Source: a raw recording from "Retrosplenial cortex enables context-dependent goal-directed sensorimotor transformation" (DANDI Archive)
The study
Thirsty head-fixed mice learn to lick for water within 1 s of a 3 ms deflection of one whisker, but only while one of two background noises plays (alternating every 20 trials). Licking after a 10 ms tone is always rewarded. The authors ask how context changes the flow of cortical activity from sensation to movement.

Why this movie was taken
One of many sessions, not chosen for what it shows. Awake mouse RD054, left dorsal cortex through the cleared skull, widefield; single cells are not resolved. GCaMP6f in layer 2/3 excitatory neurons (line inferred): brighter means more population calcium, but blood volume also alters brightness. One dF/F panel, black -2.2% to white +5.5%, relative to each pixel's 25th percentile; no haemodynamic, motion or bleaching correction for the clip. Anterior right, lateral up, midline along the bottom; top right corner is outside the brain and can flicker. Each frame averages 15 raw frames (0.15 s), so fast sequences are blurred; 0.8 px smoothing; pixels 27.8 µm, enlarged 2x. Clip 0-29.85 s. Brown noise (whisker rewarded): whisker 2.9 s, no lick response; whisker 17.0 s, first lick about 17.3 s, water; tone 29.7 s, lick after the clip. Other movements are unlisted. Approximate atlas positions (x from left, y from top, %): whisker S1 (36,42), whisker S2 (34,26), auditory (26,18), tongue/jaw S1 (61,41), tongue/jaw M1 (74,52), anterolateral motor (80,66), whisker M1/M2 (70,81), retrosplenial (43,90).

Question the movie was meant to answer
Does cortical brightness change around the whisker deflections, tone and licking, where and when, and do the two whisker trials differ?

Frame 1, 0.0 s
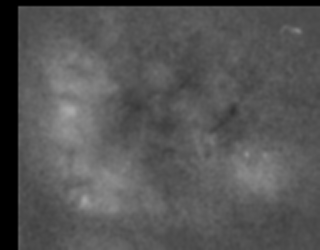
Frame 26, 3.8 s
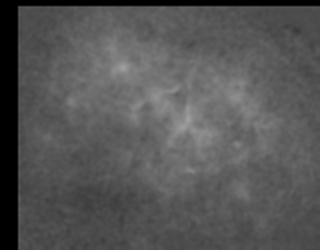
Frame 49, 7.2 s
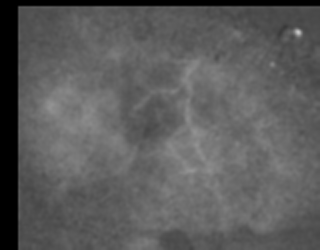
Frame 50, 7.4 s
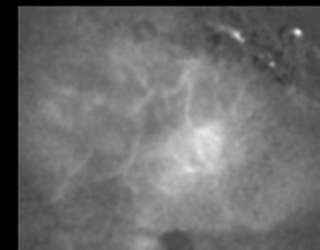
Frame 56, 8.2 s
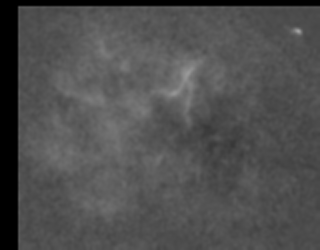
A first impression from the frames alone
The same limb-up, frontal-down pattern appears at 0.8 s and just before the rewarded lick at 17.0 s. Seen: at 0.8 s and at 17.0 s a patch lights nearly the same medial limb site while anterolateral frontal cortex drops below its neighbours at nearly the same place. The frontal area had been raised at 0.0 s. The notes treated the 17.0 s frontal dip as isolated. The first occurrence precedes an unrewarded deflection by about 2 s; the second straddles the deflection and precedes the lick by about 0.3 s. Inference: this may be a recurring network state, such as movement preparation that briefly suppresses frontal licking cortex, and not a touch response. Two examples could be chance, and tiny bright dots in both frames hint at a shared brain position.

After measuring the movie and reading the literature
Limb-area brightening, frontal dimming: one pattern seen twice
In one mouse, limb cortex brightened while frontal cortex dimmed, with nearly the same map twice in 30 seconds; the stronger case began before the whisker was touched, but the same mouse's other success lacked it, so no link to the lick is shown.

The decisive tests could not be run: there is no paw, jaw or pupil trace, no full session and no raw image to register. What follows concerns two episodes in one of six clips.

Twice, this mouse's cortex took on much the same configuration: a patch over probable hindlimb/trunk or medial forelimb cortex was bright while anterolateral frontal cortex was darker than its surroundings. The frontal minima at 0.75 and 16.8 s nearly coincide. Frame 6 is the clip's best match to the later map (r 0.88), also for the frontal part alone (0.76), under every baseline tried. The first reader's observation is right, with qualifications. The later case is twice as strong, the run-ups differ, and whether the first frontal value is truly "below baseline" depends on the reference.

It is not a touch response: the later map is present at 16.65 s, before the deflection at 17.0 s. Preparation to lick is poorly supported. The first case precedes an ignored touch by two seconds and fades. The same mouse's other rewarded touch shows the opposite frontal sign: one of two hits.

Could the picture-making produce it? Subtracting a percentile changes signs, not the match. Averaging 15 raw frames blurs onset by 0.15 s, less than the lead over touch. A 30 s excerpt cannot establish recurrence. Blood or displacement may contribute: GFP also darkens frontally, and fine texture predicts the first frontal dip fully and the second by half, though not the first limb rise. Yet simultaneous opposite change was 2.15 and 0.94% against 0.34% in the one GFP clip, and two of three other GCaMP mice gave about 1% with different maps. Calcium is the likelier carrier; that is inference.

Is the recurrence special? The evidence divides. Whole-clip phase-shuffled data match in about 40% of runs, the reader's own refuting result, and one frame in ten has an equally good distant partner, in GFP too. Surrogates built without the two events match in at most 1%, and none reach the second event's opposed change. A distinct, sharp second event is supported; a recurring state is not established.

I conclude that this is a passing opponent fluctuation of limb and orofacial sensorimotor cortex, perhaps tied to unlogged posture or limb movement. The source paper does not report it in the parts read. Nearest is the same laboratory's whisker-evoked orofacial suppression; what remains new is the pairing without a cue, in two examples.

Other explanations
(1) Lick preparation that first suppresses frontal licking cortex: about 7%. For: strongest just before the 17.0 s hit. Against: 1 of 2 hits has it; the first case precedes a miss by 2 s and had faded (r about 0.3) by 2.25-2.7 s, then 0.47 at 2.85 s with frontal at +0.5; the cue time is not known to the mouse (inference). (2) Touch response: under 3%; the map is present at 16.65-16.8 s. (3) Chance resemblance of frames drawn from a few modes: about 15%. For: four modes hold about 95% of variance, 39-41% of whole-clip surrogates match, and one frame in ten has such a partner. Against: event-free surrogates match in 0-1%, frontal-only match also best. (4) Blood volume or displacement: about 13%. For: fine-texture components (motion, vessels and neural texture mixed) predict the f6 frontal value fully (-0.55 of -0.55), half of f113 (-0.52 of -1.10), and most of the f113 limb rise (1.79 of 2.42); outside-brain rim components predict half of the f113 dip (-0.56). GFP shows diffuse frontal darkening to -0.96%, and its whole-map r reaches 0.78. Against: no prediction of the f6 limb rise from texture (-0.01 of 1.47), nor of the f6 dip (+0.25) or f114 dip (+0.02) from the rim; high-pass r between f6 and f113 only 0.15, though that is f6's best distant match; the GFP darkening has a different map (r 0.12).

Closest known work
Nearest: PMC8285666 (opened, passages), same laboratory. Whisker deflection in expert hit trials is followed by a transient drop in tongue/jaw cortex that helps withhold early licks, then gradual limb/trunk increase. Same: orofacial dip, limb rise, lick task. Differs: cue-evoked and averaged; here the dip starts before the cue, lies more anterolaterally, and coincides with the limb rise. What is left as new: two single-clip examples of that pairing without a cue. PMC9671502 (opened, passages): limb cortex is most informative about upcoming self-initiated lever pulls, with mostly similar decoding times for licks and paw movements. Differs: lever-pull averages, no limb-up/frontal-down map in the passages read. PMC12871110 (opened, passages): recurring cortical motifs in mice making spontaneous forepaw movements; this motif was not identified in the passages read. PMC9722264 (opened, passages): spontaneous slow waves mostly run anterior to posterior; no such pairing seen. PMC13313688 (source, opened): pre-stimulus connectivity only.

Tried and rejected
Whole-map r alone as a detector: it gives 0.78 in GFP and 0.82 during licking with frontal cortex raised. Limb-minus-frontal contrast: f6 ranks only 23rd. Shared position from bright dots: high-pass r 0.15. Travelling wave: the dark patch moves in the first case but appears in place in the second. Whole-clip surrogates contain the event, so event-free ones were added. Baseline artefact: seven references leave f6 the best match. A check failed on an import. Searches 17-19, 22-24, 29, 30 and 35 found no paper describing this exact pairing.

